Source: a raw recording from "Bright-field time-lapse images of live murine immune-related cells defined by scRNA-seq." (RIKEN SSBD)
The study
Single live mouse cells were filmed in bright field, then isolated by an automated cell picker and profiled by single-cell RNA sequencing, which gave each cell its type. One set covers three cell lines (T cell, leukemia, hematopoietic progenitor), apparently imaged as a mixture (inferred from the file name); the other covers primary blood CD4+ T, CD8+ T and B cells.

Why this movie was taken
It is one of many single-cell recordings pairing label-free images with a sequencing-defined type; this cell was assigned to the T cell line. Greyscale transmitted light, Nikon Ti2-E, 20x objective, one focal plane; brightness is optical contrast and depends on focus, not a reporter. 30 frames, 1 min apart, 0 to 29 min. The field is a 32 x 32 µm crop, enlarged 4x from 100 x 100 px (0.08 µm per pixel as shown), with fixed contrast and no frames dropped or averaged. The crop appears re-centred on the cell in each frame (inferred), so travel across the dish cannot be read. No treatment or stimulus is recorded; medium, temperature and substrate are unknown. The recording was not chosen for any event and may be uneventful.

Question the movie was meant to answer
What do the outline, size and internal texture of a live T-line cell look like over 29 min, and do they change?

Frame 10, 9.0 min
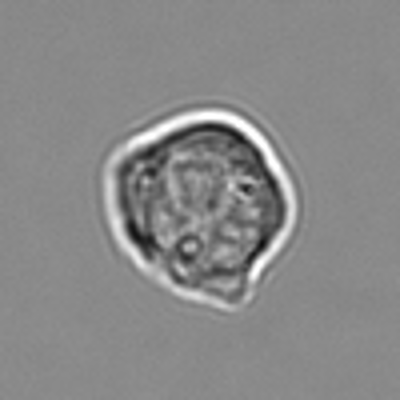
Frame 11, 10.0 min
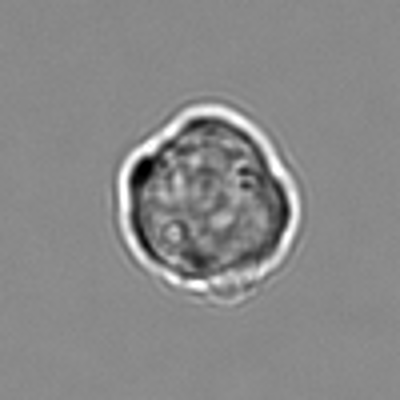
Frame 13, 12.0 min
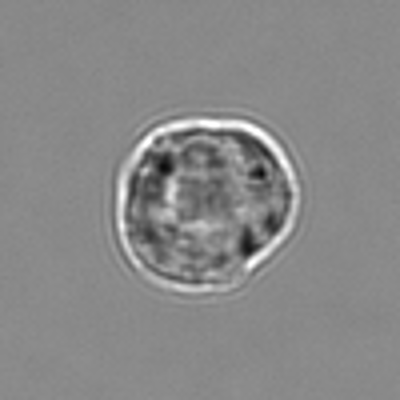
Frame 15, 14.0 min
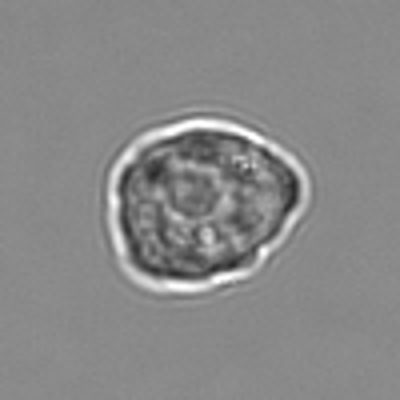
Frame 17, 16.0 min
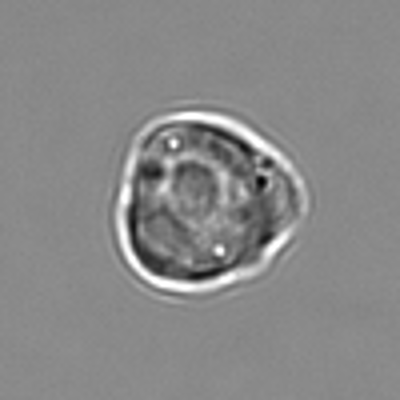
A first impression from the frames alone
Surface and internal landmarks seem to converge on one flank over ten minutes before the cone forms. Seen by eye: the wedge at 9 min leaves a crumpled flap (10-11 min), then a notch or kink (12-14 and 16 min). Its position steps round the rim toward the flank that carries the knob (18 min) and cone (19 min), about a sixth to a fifth of a turn in all and almost always in the same sense. A bright granule on the wedge side (13-17 min) appears to move the same way. The dark granules on the other side of that flank drift in the opposite sense toward it (11-19 min). Rotation in the plane cannot give opposite senses. Known from other work: in amoeboid cells the cortex flows toward a contractile rear and carries folds and organelles with it. Inference: the wedge and cone may be episodes of one slow cortical flow that gathers material at a pole, which the notes treat as separate protrusions. Feature identity is uncertain at one-minute sampling, and the kink was nearly smooth at 15 min.

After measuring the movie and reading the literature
Apparent convergence before the cone is not shown
In one T-line cell a shallow dent on the edge shifts by about a tenth of a turn toward the side where a cone later forms, but only 11 of 23 blindly linked internal spots moved toward that side, so a gathering of material there is not shown, although a weak one cannot be ruled out.

The first reader proposed that, in the ten minutes before this T-line cell pushes out a cone, folds and granules from both sides gather on that flank, as a slow cortical flow would make them do. The test the claim most needs came out without support: of 23 blindly linked spots in frames 10-20, 11 moved toward the flank (48%, interval 27-69%). Flows of 5-10 degrees per minute, imposed on the same images, gave 72-88%. Filming every few seconds with cortical labels and a myosin inhibitor, and any depth information, cannot be had from this record. This is one cell and one cone.

Seen: the wedge at about 70 degrees (frame 10) is followed by a notch at 63, 60, 42 and 36 degrees (frames 12-15), a tenth of a turn. The notch is about one native pixel deep and missing in frames 16 and 18. The weak patch of edge left by the wedge stays near 50 degrees through frames 14-18 and never reaches the cone at about 3 degrees. The notch may be the shoulder of a new bulge already rising to the right (inference).

By hand, one bright and one dark granule can be drawn with opposite senses. The bright path has a 70-degree jump, and the dark granule first retreats from -18 to about -50 degrees.

Results leaning the other way: four of six fitted flow steps are convergent; 11 of 19 links are toward the exact cone angle; 8 of 14 in frames 14-20; convergence remained positive after translation in frames 17-19, with little gain in fit. None exceeds its noise. Consecutive frames barely match better than unrelated ones (0.70 against 0.68), so a weak flow is not excluded.

Opposite senses exclude only rotation in the plane; rolling, or an interior shift, would look the same. That rival is weak too: linked spots show no net rightward motion. Re-centring on an outline pulled by the cone, and a single focal plane, could have produced part of the impression.

Three of five other movies contain seven protrusions; 12 of 20 preceding links go toward them, too few to decide.

The record says nothing of this, and its paper was not found. The nearest paper opened describes transient uropod-like protrusions and sequential blebs with cytoplasm flowing toward them in treated T cells (PMC2808253). Only two-sided gathering beforehand would be new, and it is not shown. I favour separate transient blebs plus mislinking, about 70%.

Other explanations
1. Slow cortical flow gathering material at a pole (first reader), about 8%. For: hand-linked features of opposite sense; the positive signs listed under 'against' above; cortical flow is real in amoeboid cells (PMC4328143). Against: 11 of 23 blind links, where a control flow of 5-10 deg/min gives 72-88%; the old rim site does not reach the cone; the dark granule first moves away. Untested: actin, myosin, inhibitor, 2-5 s sampling.

2. Rolling about an axis in the image plane, or the interior shifting toward the flank, about 12%. For: it gives opposite angular senses above and below the centre, so the first reader's logic excludes only in-plane rotation; f16-17 fits translation. Against: linked spots show no net rightward motion (mean dx -0.02 um, 39% rightward), and the direction varies between steps. No z data, so not testable here.

3. In-plane whole-cell rotation, about 3%. Rotation terms are small at f16-20 (0.04 to -0.19).

4. Processing or excerpting, about 7% as sole cause. Re-centring and a centroid pulled by the bulge or cone can alter angles, especially of spots only 3 um from the centre; one focal plane lets spots change polarity or vanish; 4x bicubic enlargement makes a one-pixel notch look smoother than it was. No splice found.

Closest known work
Nearest: PMC2808253 (opened, passages). Nocodazole-treated CCRF-CEM T cells form small uropod-like protrusions that appear transiently and retract, and sequential blebs in one region with cytoplasmic flow toward the blebbing area. Same: T-line cells, transient protrusions, interior moving toward the active side. Differs: drug and chemokine, ICAM-1 substrate. What is left as new: only rim folds and granules arriving from both sides before the protrusion, which is not shown here.

PMC4328143 (opened, passages): contractility fluctuations and cortical flow polarise zebrafish stable-bleb cells. Differs: labelled cortex, measured flow, stable polarity.

PMC13503823 (opened, passages): endo-lysosomes accumulate at the uropod of chemokine-polarised murine T cells, with retrograde actin flow. Differs: stimulated, migrating, labelled.

PMC7028084 (opened, passages): Arp3 loss gives transient balloon-like protrusions in T cells. Differs: perturbation, no granule convergence in the passages read.

PMC9337749 (opened, keyword search only): bleb review; the search returned no relevant passage.

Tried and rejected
Curvature kymograph from the outer fringe: too noisy. Row-to-row correlation of rim, inner ring and radius at best lag: 0.42, 0.37, 0.50 against 0.32, 0.31, 0.43 for unrelated pairs, so weak. Patch-flow convergence: passes controls but is noise-dominated.

Withdrawn from my first version: that two dim sectors in f12-13 by themselves prove a new site (several minima occur in most frames); that the old sector fades after f13 (it persists near 50 deg); that no other movie has a protrusion event (7 do exist).

Axis scan of links: 39-61% toward whichever axis is chosen, highest at 150 deg, not at the cone.

Post hoc: in f4-9 the dimmest rim sector runs -39, -12, 30, 36, 57, 81 deg, 120 deg clockwise, permutation p = 0.001 in this movie, none in five others. It passes the later cone angle in the opposite sense to the claimed kink drift. One case; frame shuffling ignores temporal autocorrelation.

